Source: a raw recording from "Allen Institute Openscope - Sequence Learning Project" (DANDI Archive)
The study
Head-fixed mice on a running wheel passively watch three 2 s greyscale natural movie clips (A, B, C) while two-photon microscopy images visual cortical areas. It asks whether neurons come to predict a trained A-B-C sequence, and whether this is common to several areas.

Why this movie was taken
One of many recordings, not chosen for its content; a random-order session after 4 recorded training sessions, 54 min in. Awake female mouse, 168 days, Cux2-CreERT2;Camk2a-tTA;Ai93(TITL-GCaMP6f); posteromedial visual cortex (PM), 280 µm deep. GCaMP6f in upper-layer excitatory neurons brightens when a cell fires. Left: fluorescence, fixed contrast. Right: dF/F against each pixel's clip median, 0% black to +55% white, extra smoothing; flickering speckle is noise. One plane, 4 raw frames averaged per frame (about 0.37 s), 1.19 µm pixels, 0-59.58 s. Motion-corrected by the authors; no bleaching correction. Stimuli, by onset (s): A from before 0; C 4.8, 6.8; A 8.8; grey 10.8; A 12.8; grey 14.8; C 16.8; A 18.8-22.8; C 24.8; B 26.8; grey 28.8; B 30.8; A 32.8; B 34.8; C 36.8; grey 38.8; B 40.8-44.8; grey 46.8, 48.8; B 50.8-54.8; grey 56.8; A 58.8. Running (cm/s, 3 s means): 23-63 until 24 s, 5 at 24-27, 53 at 27-33, 20 at 33-36, 0 at 36-51, then 1-7.

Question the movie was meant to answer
Which cells change in brightness, when, and does this relate to the clips, grey screen or running?

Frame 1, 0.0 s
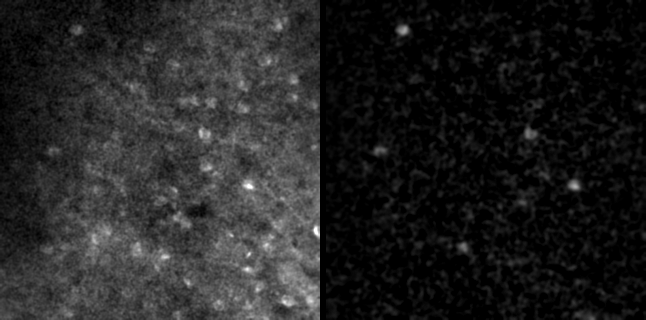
These are excitatory neurons of upper cortical layers in PM, a higher visual area that receives much of its input from primary visual cortex. When one fires, voltage-gated channels admit calcium, which binds GCaMP6f. The indicator brightens within tens to hundreds of milliseconds and fades over several hundred milliseconds or more as calcium is cleared, so each frame reports recent spiking smeared in time. Many somata appear as rings because GCaMP is largely kept out of the nucleus; the haze between them is probably dendrites, axons and out-of-focus cells, and the dark patch below centre is probably a blood vessel.

Shuffled clips and grey screens now break the trained A-B-C order, so a cell's response to a clip can be compared across different preceding stimuli. Locomotion is a rival explanation, since running and arousal change visual cortical gain in other work.

Clip A is playing and the mouse is running fast, yet activity is sparse: about five scattered somata stand clearly above their own clip medians, while most visible cells, including several bright at rest, do not. Resting brightness therefore does not mean firing, as it also reflects indicator level and focus. One frame cannot show whether A, running or spontaneous firing drives these five.

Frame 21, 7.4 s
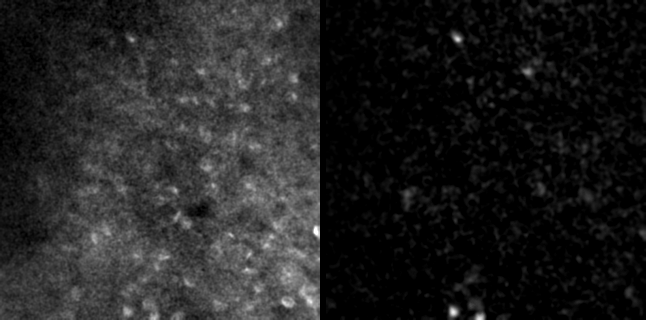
PM keeps its activity sparse, yet three neurons fire in the same order through the A clips. One right of the vessel fires strongly 0.3 s into the first full A (1.1 s) and again 0.2 s into the next (3.0 s), each time fading within about a second. One near the top right peaks 1.1 s (1.9 s) and then more strongly 0.9 s (3.7 s) into the same clips. A cell at the vessel's edge is raised 1.6 s into the A already showing (0.4 s), peaks 1.4 s into the next (2.2 s) and is weaker 0.9 s into the last. Different segments of A probably drive early, middle and late cells through short spike bursts, though two or three repeats could still be chance.

Running stays fast, so speed alone does not explain which cell fires when, though it may raise gain throughout. One upper-left neuron is active at C onset (4.8 s), quiet late in that clip, and active again 0.3-0.6 s into the second C. It also fired just after A began (3.0 s), so it is not C-specific. Cells along the lower edge, in matching positions, brighten 0.4-0.8 s into the first C and 0.3-0.6 s into the second, which suggests early-C drive. Another neuron, near the lower right corner, bursts 1.2-1.5 s into the first C (6.0-6.3 s).

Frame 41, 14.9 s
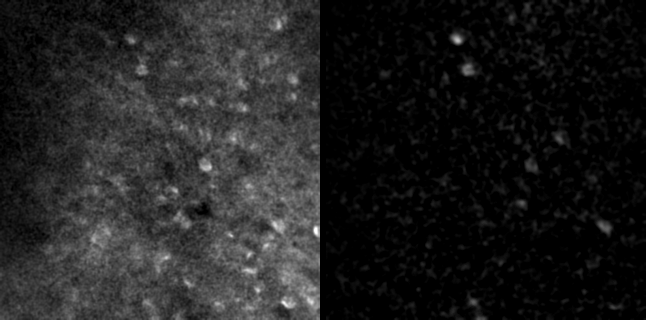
PM now repeats its A sequence in two more A clips, which makes clip content a strong explanation. The neuron right of the vessel fires 0.1-0.5 s into the first (8.9-9.3 s) and 0.2 s into the second (13.0 s). The top-right neuron peaks 0.9 s (9.7 s) and 1.0 s (13.8 s) in and is silent in the grey between. The vessel-edge cell is raised late in both (10.4 and 13.8-14.5 s). These three probably follow early, middle and late segments of A.

An upper-left neuron is dark at 10.1 s, bursts strongly 0.4 s after A gives way to grey (11.2 s), fades through 13.8 s, and is raised again at the next A-to-grey switch (14.9 s). That would suit late-A drive or an offset response, though two repeats could still be chance.

Grey does not silence the population: a lower-left cell builds from 11.2 s to a strong plateau 1.1-1.9 s into it, then fades once A returns. Grey itself, spontaneous firing or running-related input could drive this, as the mouse is still running fast. The neuron I tentatively linked to C is active again at 14.9 s with no C showing, which further weakens that idea.

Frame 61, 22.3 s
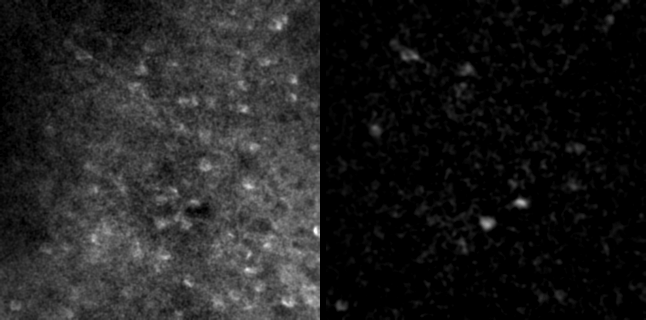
PM fires the A sequence twice more, and a lower-left neuron repeats its grey response. That neuron builds again through the second grey, from 15.6 s to a plateau at 16.4-16.8 s, then fades during C. It was silent in the clips between, so grey, rather than running, is now the likelier drive.

The top-right neuron fires strongly 0.9 s into the first A (19.7 s) and 0.8 s into the next (21.6 s), and has almost faded by 22.3 s. The neuron right of the vessel leads it each time (19.0-19.4 and 21.2 s), and the vessel-edge cell follows (20.1-20.5 and 22.0-22.3 s). C preceded the first of these A clips and A the second, so clip content matters more than sequence for all three.

The upper-left A-to-grey neuron peaks 0.5 s into grey (15.3 s), supporting its tie to A's end. It is modestly raised late in A at 20.5 s and its upper-left neighbour at the A-to-A switch (20.9 s), so late-A drive remains as plausible as an offset response. That neighbour and a lower-edge cell are also raised 0.3-0.7 s into C, as in the earlier C clips.

A different cell bursts late in C (18.6-19.0 s). Most visible cells stay quiet despite fast running, so locomotion alone explains little.

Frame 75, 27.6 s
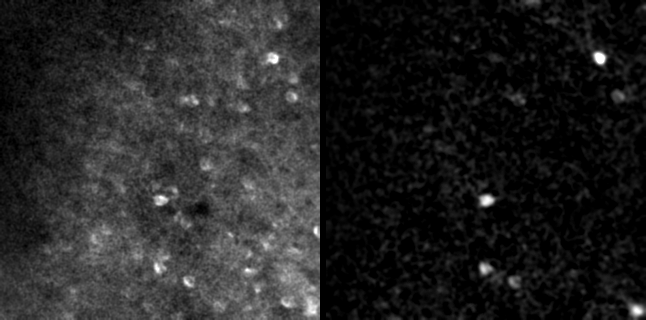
PM moves through largely different sets of cells as the clip changes from A to C to B. In A, the early, middle and late cells again take turns: the neuron right of the vessel fires strongly at 23.1 s, the top-right one at 23.5-23.8 s (0.7-1.0 s in), and the vessel-edge one weakly at 24.2-24.6 s. By 24.2 s the top-right cell is back at baseline, so its burst was brief. A left neuron and one at the lower edge also burst at 23.5 s, then an upper-middle and a right-edge one at 24.2 s.

In C, a lower-right neuron and an upper one burst strongly by 25.3 s, the lower-right one with calcium in an adjoining dendrite; a second upper neuron joins at 25.7 s and keeps residual calcium at 26.8 s. Two lower-edge cells are moderately raised from C onset (24.9-25.3 s), as in earlier C clips. Mean running has dropped to about 5 cm/s, so strong firing does not require sustained fast running.

The movie's first B then recruits a top-right neuron, one beside the vessel and several lower cells by 27.6 s. B content is plausible, but running resumes around then, so gain or arousal may contribute.

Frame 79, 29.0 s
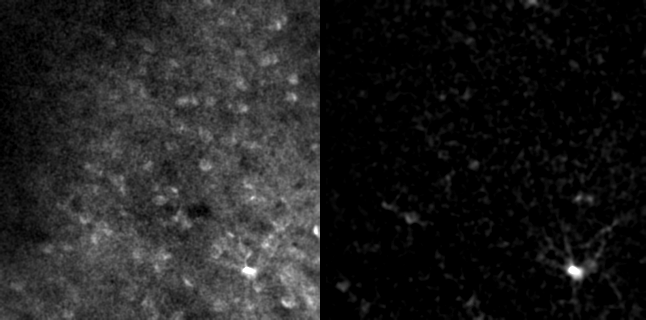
PM briefly recruits a cluster of neurons during B, then falls nearly silent as a few others take over. The ensemble noted at 27.6 s grows at 27.9 s, 1.1 s into B, as a second top-right neuron and one of the lower cells brighten sharply. Most dim by 28.3 s, the first top-right neuron more slowly, while B is still showing and average running is fast. This is probably a shared response to a segment of B rather than a sustained locomotor effect. A right-edge neuron appears at 28.3 s and another near the vessel bursts at 28.7 s.

One lower-right neuron, faint at 28.7 s, then fires strongly at 29.0 s, and its dendrites brighten too. Back-propagating spikes probably open calcium channels along them, revealing basal or oblique branches lying in this plane. With B ending at 28.8 s, late-B drive, an offset response and spontaneous bursting all remain possible; the next B, at 30.8 s, will help.

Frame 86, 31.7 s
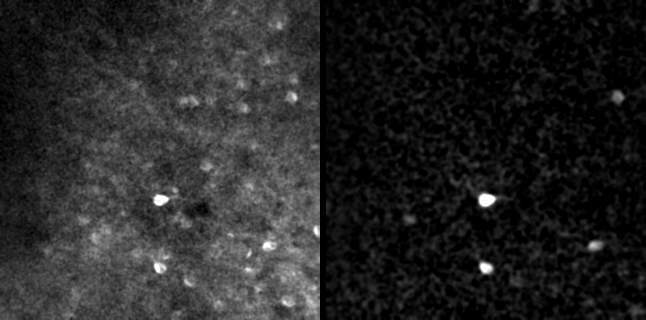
PM keeps a few cells firing through the grey screen, then briefly recruits the earlier B group during the second B. The lower-right neuron stays bright until 29.4 s and fades by 30.5 s. Its dendrites dim sooner, probably because thin branches, with more membrane per volume, clear calcium faster than the soma. The lower-left neuron that built up in both earlier greys does so again, from 29.0 s to a strong signal at 30.2-30.5 s. Three greys after A or B, with nothing comparable in the clips between, make grey-related drive likely. A central neuron also rises by 30.5 s, before B begins, so B cannot have triggered it.

Activity is sparse 0.5 s into B, but by 31.7 s (0.9 s in) the vessel-side neuron and the lower one that responded 0.8 s into the first B burst strongly again, while two on the right brighten less. Early-to-mid B content is the likely drive: C preceded that B, grey this one, and running was already fast. The upper-right cell was also active in grey (29.8 s), so it is less B-specific.

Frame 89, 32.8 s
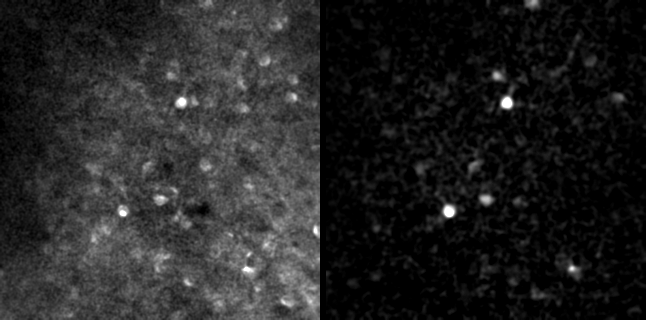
PM passes activity from one small group to another across the second B, probably as different parts of the clip drive different cells. The early lower neuron fades from 31.7 s, while a neighbouring lower neuron bursts at 32.0 s (1.2 s into B) and is already dimming by 32.4 s. This neighbour is the lower cell that brightened sharply 1.1 s into the first B, so mid-B drive gains support. The vessel-side neuron stays strong through 32.0 s, then keeps a weaker signal to 32.8 s, reflecting slow calcium clearance or a few continuing spikes.

By 32.8 s, an upper-middle neuron and one left of the vessel have burst. The frame pools about 0.37 s around the switch to A, so A's first moments cannot be excluded by timing alone; but neither cell fired at any earlier A onset, so late-B or spontaneous input is likelier. The lower-right neuron that fired strongly around the first B's end is moderately raised too, which makes late-B drive more plausible for it, although the match in strength is poor.

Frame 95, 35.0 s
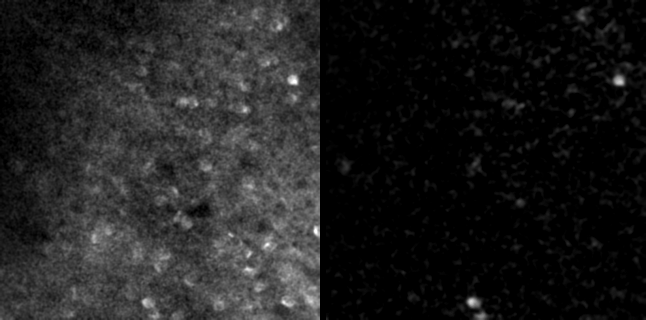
Clip A again drives the mid-A neuron in PM, now for the eighth A clip in a row. The top-right cell starts rising 0.7 s into A (33.5 s), peaks at 1.1 s (33.9 s) and is faint by 1.5 s (34.3 s). B came before this A and average running is slower, so clip content looks more important than sequence or speed. Its early partner right of the vessel is only weakly raised 0.3 s in (33.1 s), and the vessel-edge late-A cell barely changes, so response size varies even when timing holds.

The cells that fired as A began mostly fade: the one left of the vessel is gone by 33.5 s, while the upper-middle neuron keeps a weak signal. It and its upper neighbour then brighten modestly together at 34.3 s, probably through renewed spiking. The neighbour is the cell that burst late in A at 24.2 s, so late-A drive is possible for it, although it was also active at the end of the last B.

A right-edge neuron rises from 34.3 s and is strongest at 35.0 s, so B, starting at 34.8 s, cannot have triggered it. Lower-edge cells appear 0.2 s into B; they did not fire at this phase of the two earlier B clips, so late-A or spontaneous input is likelier.

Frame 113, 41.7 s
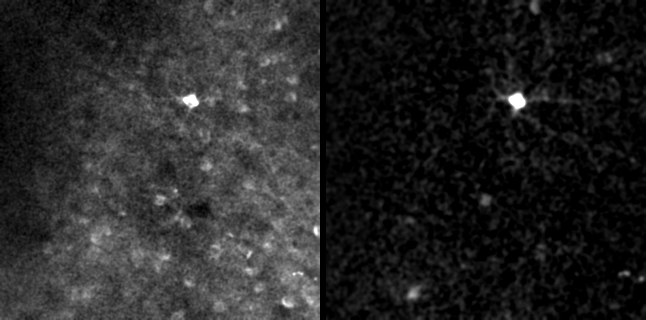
PM keeps firing in brief bursts after the mouse stops running, so even its strongest events do not need locomotion. The right-edge neuron peaks at 35.7 s and stays strong at 36.1 s, when an upper-left cell joins; a lower and a lower-edge cell peak at 36.5 s. The vessel-side and lower neurons that led the first two B clips barely respond to this one, as running slows, so B does not recruit them every time. Nearly all fade by 37.2 s, as C begins. Two lower-edge neurons, active 0.2 s into B, brighten again then, and one is bright in grey at 39.5 s, which argues against drive by a single clip. The lower-left grey neuron is only faintly raised by 40.6 s, far weaker than in the three greys seen during running, and almost all other visible cells are quiet.

By 41.7 s, 0.9 s into B, an upper neuron fires intensely and its radiating dendrites fill with calcium, probably through back-propagating spikes. The same cell burst in C at 25.3-25.7 s and fired modestly late in C here (38.4 s), but not at 36.1 s, so B content alone is a weak explanation; preceding grey, behavioural state or spontaneous bursting could contribute. A lower-left neuron raised 0.9 s into both B clips, running or still, is a better, if tentative, B candidate. The vessel-side B cell is weakly raised too.

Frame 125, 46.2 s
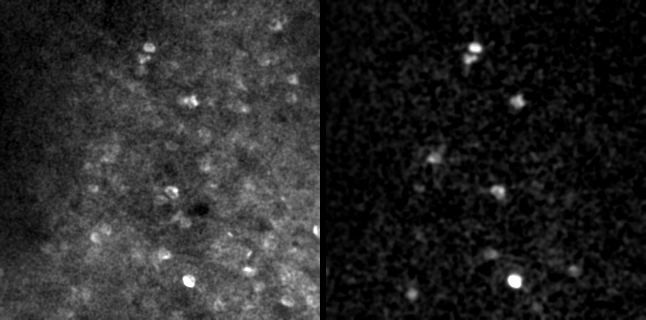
PM receives three B clips in a row (from 40.8, 42.8 and 44.8 s) with the mouse still, and several neurons recur at similar clip phases, making B content a stronger explanation than running. The lower neuron that burst 1.1-1.2 s into the first two B clips of the movie bursts as strongly 1.3 s into the first of these (42.1 s) and 1.4 s into the third (46.2 s), but stays weak in the second. It now looks tuned to mid-to-late B whether the mouse runs or not. The lower-left B candidate is raised 0.9, 1.1 and 1.0 s into the three repeats and mostly quiet between them, suggesting mid-B drive. Another lower neuron brightens 0.4 s into the second B and strongly 0.6 s into the third, when the vessel-side B cell also returns. An upper neuron is active 1.7 s into the first B, weaker at 1.5 s in the second and strong at 1.4 s in the third, suggesting late-B drive. The haze between cells rises mid-clip in the first and third B clips but not the second, so shared neurite activity follows B too.

Response strength varies: PM is quiet at 43.9-44.7 s, perhaps from adaptation or changing internal state. The intensely firing neuron's dendrites clear by 42.5 s; its soma fades slowly to 44.7 s, then brightens again by 45.1 s. It lacks a comparable burst 1.1 s into the second B, so B alone still explains it poorly.

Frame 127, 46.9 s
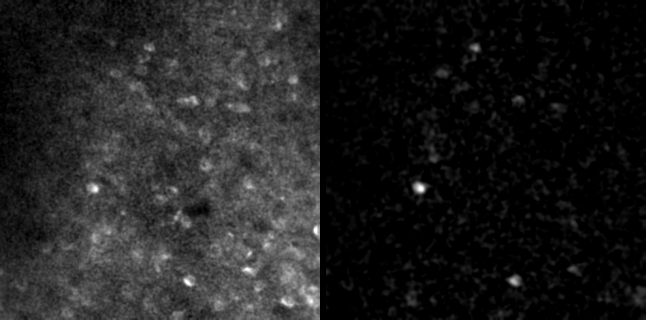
PM drops its late-B ensemble as the third B gives way to grey. By 46.5 s (1.7 s into B), the neuron left of the vessel and the upper neuron's close neighbour have faded, so clip offset cannot explain their loss. The diffuse haze falls too, as it has after the middle of most B clips; somata stay equally sharp, so this is probably less shared neurite activity.

The upper neuron of the late-B group stays strong at 46.5 s, matching its activity 1.7 s into the first B, then is faint by 46.9 s. The lower-edge neuron is already dimming at 46.5 s but keeps a moderate signal, probably slower clearance of a larger calcium load. It also peaks earlier in B than the upper one, so overlapping tuning fits better than identical timing.

A left neuron that fired early in this B and was only faintly raised late in it bursts again by 46.9 s, 0.1 s into grey. The frame pools about 0.37 s, but grey would have had little time to act, so late-B or spontaneous firing is likelier. It lies above the lower-left neuron that built up in earlier greys and is a separate cell, which stays dark here.

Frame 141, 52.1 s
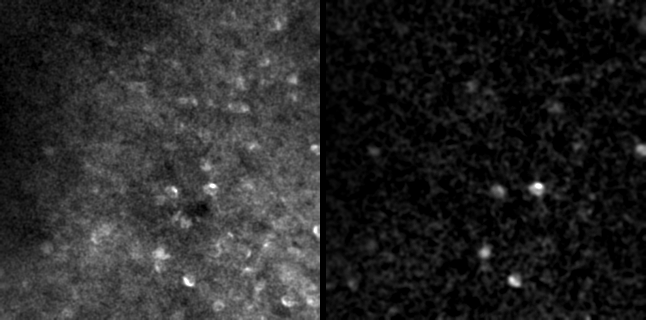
PM stays active through four seconds of grey with the mouse still, so internal or recurrent input probably drives some of these bursts. The left neuron that fired at the end of B is nearly silent by 47.7 s. Two upper neurons and a central one then light up between 48.0 and 48.8 s, too early for the second grey presentation to have driven them, and mostly fade by 49.5-49.9 s. The central one also fired late in grey at 30.5 s. The lower-left grey neuron rises only modestly, late in each presentation (48.8 and 50.6 s), well below its level during running. The neuron just left of the vessel builds from 49.2 s to an intense peak at 50.3 s, so it probably kept adding spikes faster than calcium was cleared.

A lower neuron beside the proposed early-B cell, but centred a few micrometres away from it, rises in grey from 49.9 s and is already strong at 50.6 s, before B returns at 50.8 s. Its brightness early in B is therefore not evidence for early-B drive. By 52.1 s (1.3 s into B), the lower-edge B neuron fires again after silence in grey, which strengthens B drive across different preceding stimuli. Its upper partner is not comparably active, suggesting less reliable tuning. A cell on the far side of the vessel from the earlier vessel-side B neuron also bursts.

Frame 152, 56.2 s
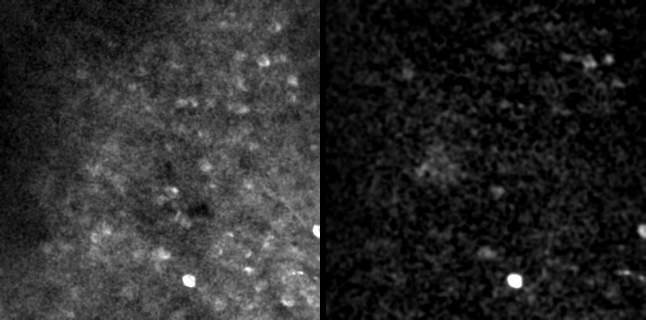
PM replays parts of its B response across three consecutive B clips, but individual neurons vary widely from repeat to repeat. The lower-edge B neuron is dark by 52.9 s, fires strongly again 1.2 s into the second B (54.0 s), is near baseline by 54.7-55.5 s, rises at 55.9 s and is intense by 56.2 s, 1.4 s into the third. It has now responded at 1.1-1.4 s in seven of nine B clips, so mid-to-late B drive is well supported, with response size probably set by internal state or recent history. The mouse is barely moving, so fast running is not needed.

The proposed early-B lower neuron is strong 0.5 s into the second B (53.3 s) but not the third, so it is less reliable. A lower-right neuron, faint at 52.9 s, bursts at 54.7 s, 1.9 s into B. It is the cell that fired around the first B's end (29.0 s) and the second's (32.8 s), so clip-end drive gains support. A right-edge neuron is raised 1.6 and 1.4 s into the last two clips. An upper-right cell, bright at 52.9-53.6 s, has no comparable burst at 54.7 s, leaving spontaneous firing open. A diffuse brightening on the left has come late in most recent B clips and is strongest here; it probably reflects neurites or an out-of-plane cell with B-locked input.

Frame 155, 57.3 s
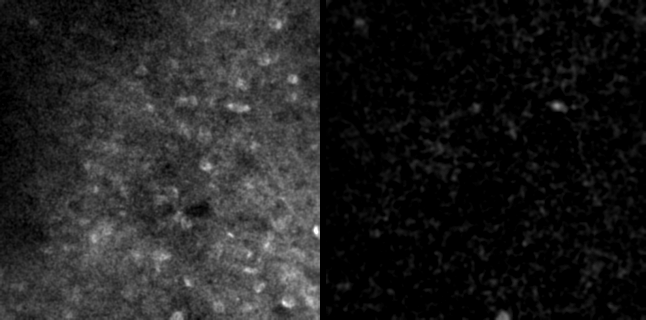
PM gives up its late-B activity as the third B ends, and only a few other neurons fire into grey. The lower-edge B neuron is already dimming at 56.6 s (1.8 s into B), weak at 57.0 s and at baseline by 57.3 s. Because its decline starts before B ends, its burst is probably tied to a mid-to-late segment rather than to clip offset. The right-edge neuron stays strong to 56.6 s and then fades, consistent with its late activity in the preceding B clip and 1.5 s into the movie's first B.

Two upper-right neurons, weakly raised at 56.2 s, peak together at 56.6 s. One has largely faded by 57.0 s, while the other keeps residual calcium longer. They may share late-B input, but one joint burst is weak evidence.

A bottom-edge neuron is bright by 57.0 s, only 0.2 s into grey, so late-B or spontaneous input is likelier than grey. An upper neuron right of centre is modestly bright at 57.0-57.3 s; it is the one that fired at 52.9-53.6 s. The left's diffuse signal falls with the overall background, which has risen during most B clips and subsided afterwards, so shared neurite activity probably drops as B ends.

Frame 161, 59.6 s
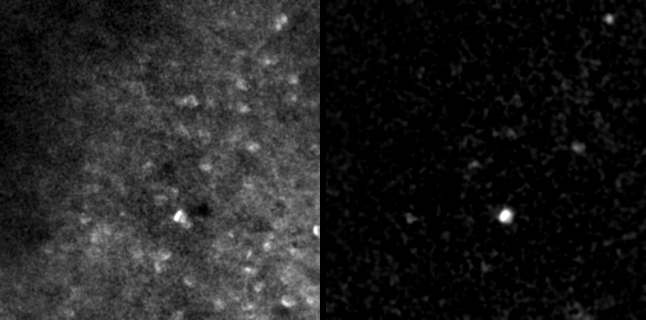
PM produces one of its strongest bursts in grey with the mouse nearly still, again pointing to internal or recurrent drive. A neuron just left of the vessel fires by 58.1 s and intensifies by 58.5 s, 1.7 s into grey, as calcium fills a thick dendrite and several finer branches, probably through back-propagating spikes. The branches dim by 58.8 s and are gone by 59.2 s, while the soma fades slowly to 59.6 s. It lies below the neuron that peaked at 50.3 s and is a separate cell, with no comparable burst earlier in the movie, so nothing ties it to grey in particular.

A central neuron above it is faint at 58.1 s, strong at 58.5-58.8 s and near baseline by 59.6 s. This one also fired late in grey at 30.5 and 48.8 s and never began a burst during a clip, which suggests a preference for grey. The lower-left grey neuron rises again from 58.1 s to a moderate level at 58.5-58.8 s. It has now done so in all seven greys, strongly in the three with fast running and weakly in the four at rest. These rises precede A, so A cannot have triggered them.

By 59.6 s, 0.8 s into A, the top-right mid-A neuron brightens on schedule, for the first time with the mouse nearly still. Its early-A partner right of the vessel, active in all eight earlier A clips, stays dark, perhaps because the mouse is not running.

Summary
Upper-layer excitatory neurons in PM probably combine visual input with recurrent and behavioural-state signals. Spiking admits calcium, which GCaMP6f reports with a slow decay. Firing stayed sparse throughout: about five somata were raised at 0.0 s, and small groups then took turns, mostly for about a second or less.

Several neurons repeated at fixed clip phases. Through the A clips, one right of the vessel fired in the first 0.5 s, a top-right one at 0.8-1.1 s, and a vessel-edge one late. The first two did so in all eight complete A clips. In B, a lower neuron peaked 1.1-1.4 s into seven of nine clips (27.9, 32.0, 42.1, 46.2, 52.1, 54.0, 56.2 s), running or still, and a vessel-side neuron at 0.6-0.9 s in five.

Grey did not silence PM. A lower-left neuron built up late in all seven greys and faded in the next clip. Other cells burst in single greys (50.3 and 58.5 s).

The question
Largely answered for this minute. The clearest clip-tied cells are the early-A and mid-A neurons and the lower B neuron; each was near silent in the other clips apart from residual calcium. The lower-left neuron is the best grey cell. These four, and the vessel-edge late-A cell, exceeded every one of 400 shuffles of the stimulus labels. No neuron passed that test for C: an upper-left and some lower-edge cells often fired early in C, but also at other times.

Fast running is neither sufficient (most cells are quiet while it lasts) nor necessary (41.7, 56.2 s) for strong firing. It may still change gain: the grey neuron brightened by at least 60% in the three greys with fast running and by about 30% or less in the four at rest, and the early-A neuron was silent in the only A seen with the mouse nearly still, while the mid-A neuron began to respond. In other work, PM neurons correlate with running in either direction and responses become more reliable [PMC8967903]. Running, time and clip order are partly confounded here: most A clips came during running and most B clips at rest. This movie alone cannot test sequence learning.

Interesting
1. The lower-left neuron responds to grey whichever stimulus came before it (A, B, C or grey), but slowly, peaking near the end. It may be released from suppression by the clips, or driven by uniform luminance, and running may amplify it. Confidence is high for the link to grey and low for the cause. Longer greys, with running and pupil size matched, would separate these.

2. The lower B neuron failed or stayed weak in two B clips (34.8 and 42.8 s), one after A with slow running and one after B at rest, yet responded after C, grey and B. The haze between cells also rose during most B clips but not that of 42.8 s, and the vessel did not brighten with it, so this is probably shared neurite activity rather than screen light. A recording of PM from the same mouse before training, at rest, shows the same mid-B rise, so neither training nor running is needed for it. Internal state or adaptation could cause the failures; many runs of repeated B, with pupil tracking, would help.

3. Strong bursts fill dendrites with calcium (29.0, 41.7, 58.5 s), and the branches clear before the soma. Back-propagating spikes are likely, but at 0.37 s per frame the order cannot be seen and local dendritic events remain possible. I am confident of the signal and moderately confident of the cause. Fast dendritic imaging with somatic recording would test it.

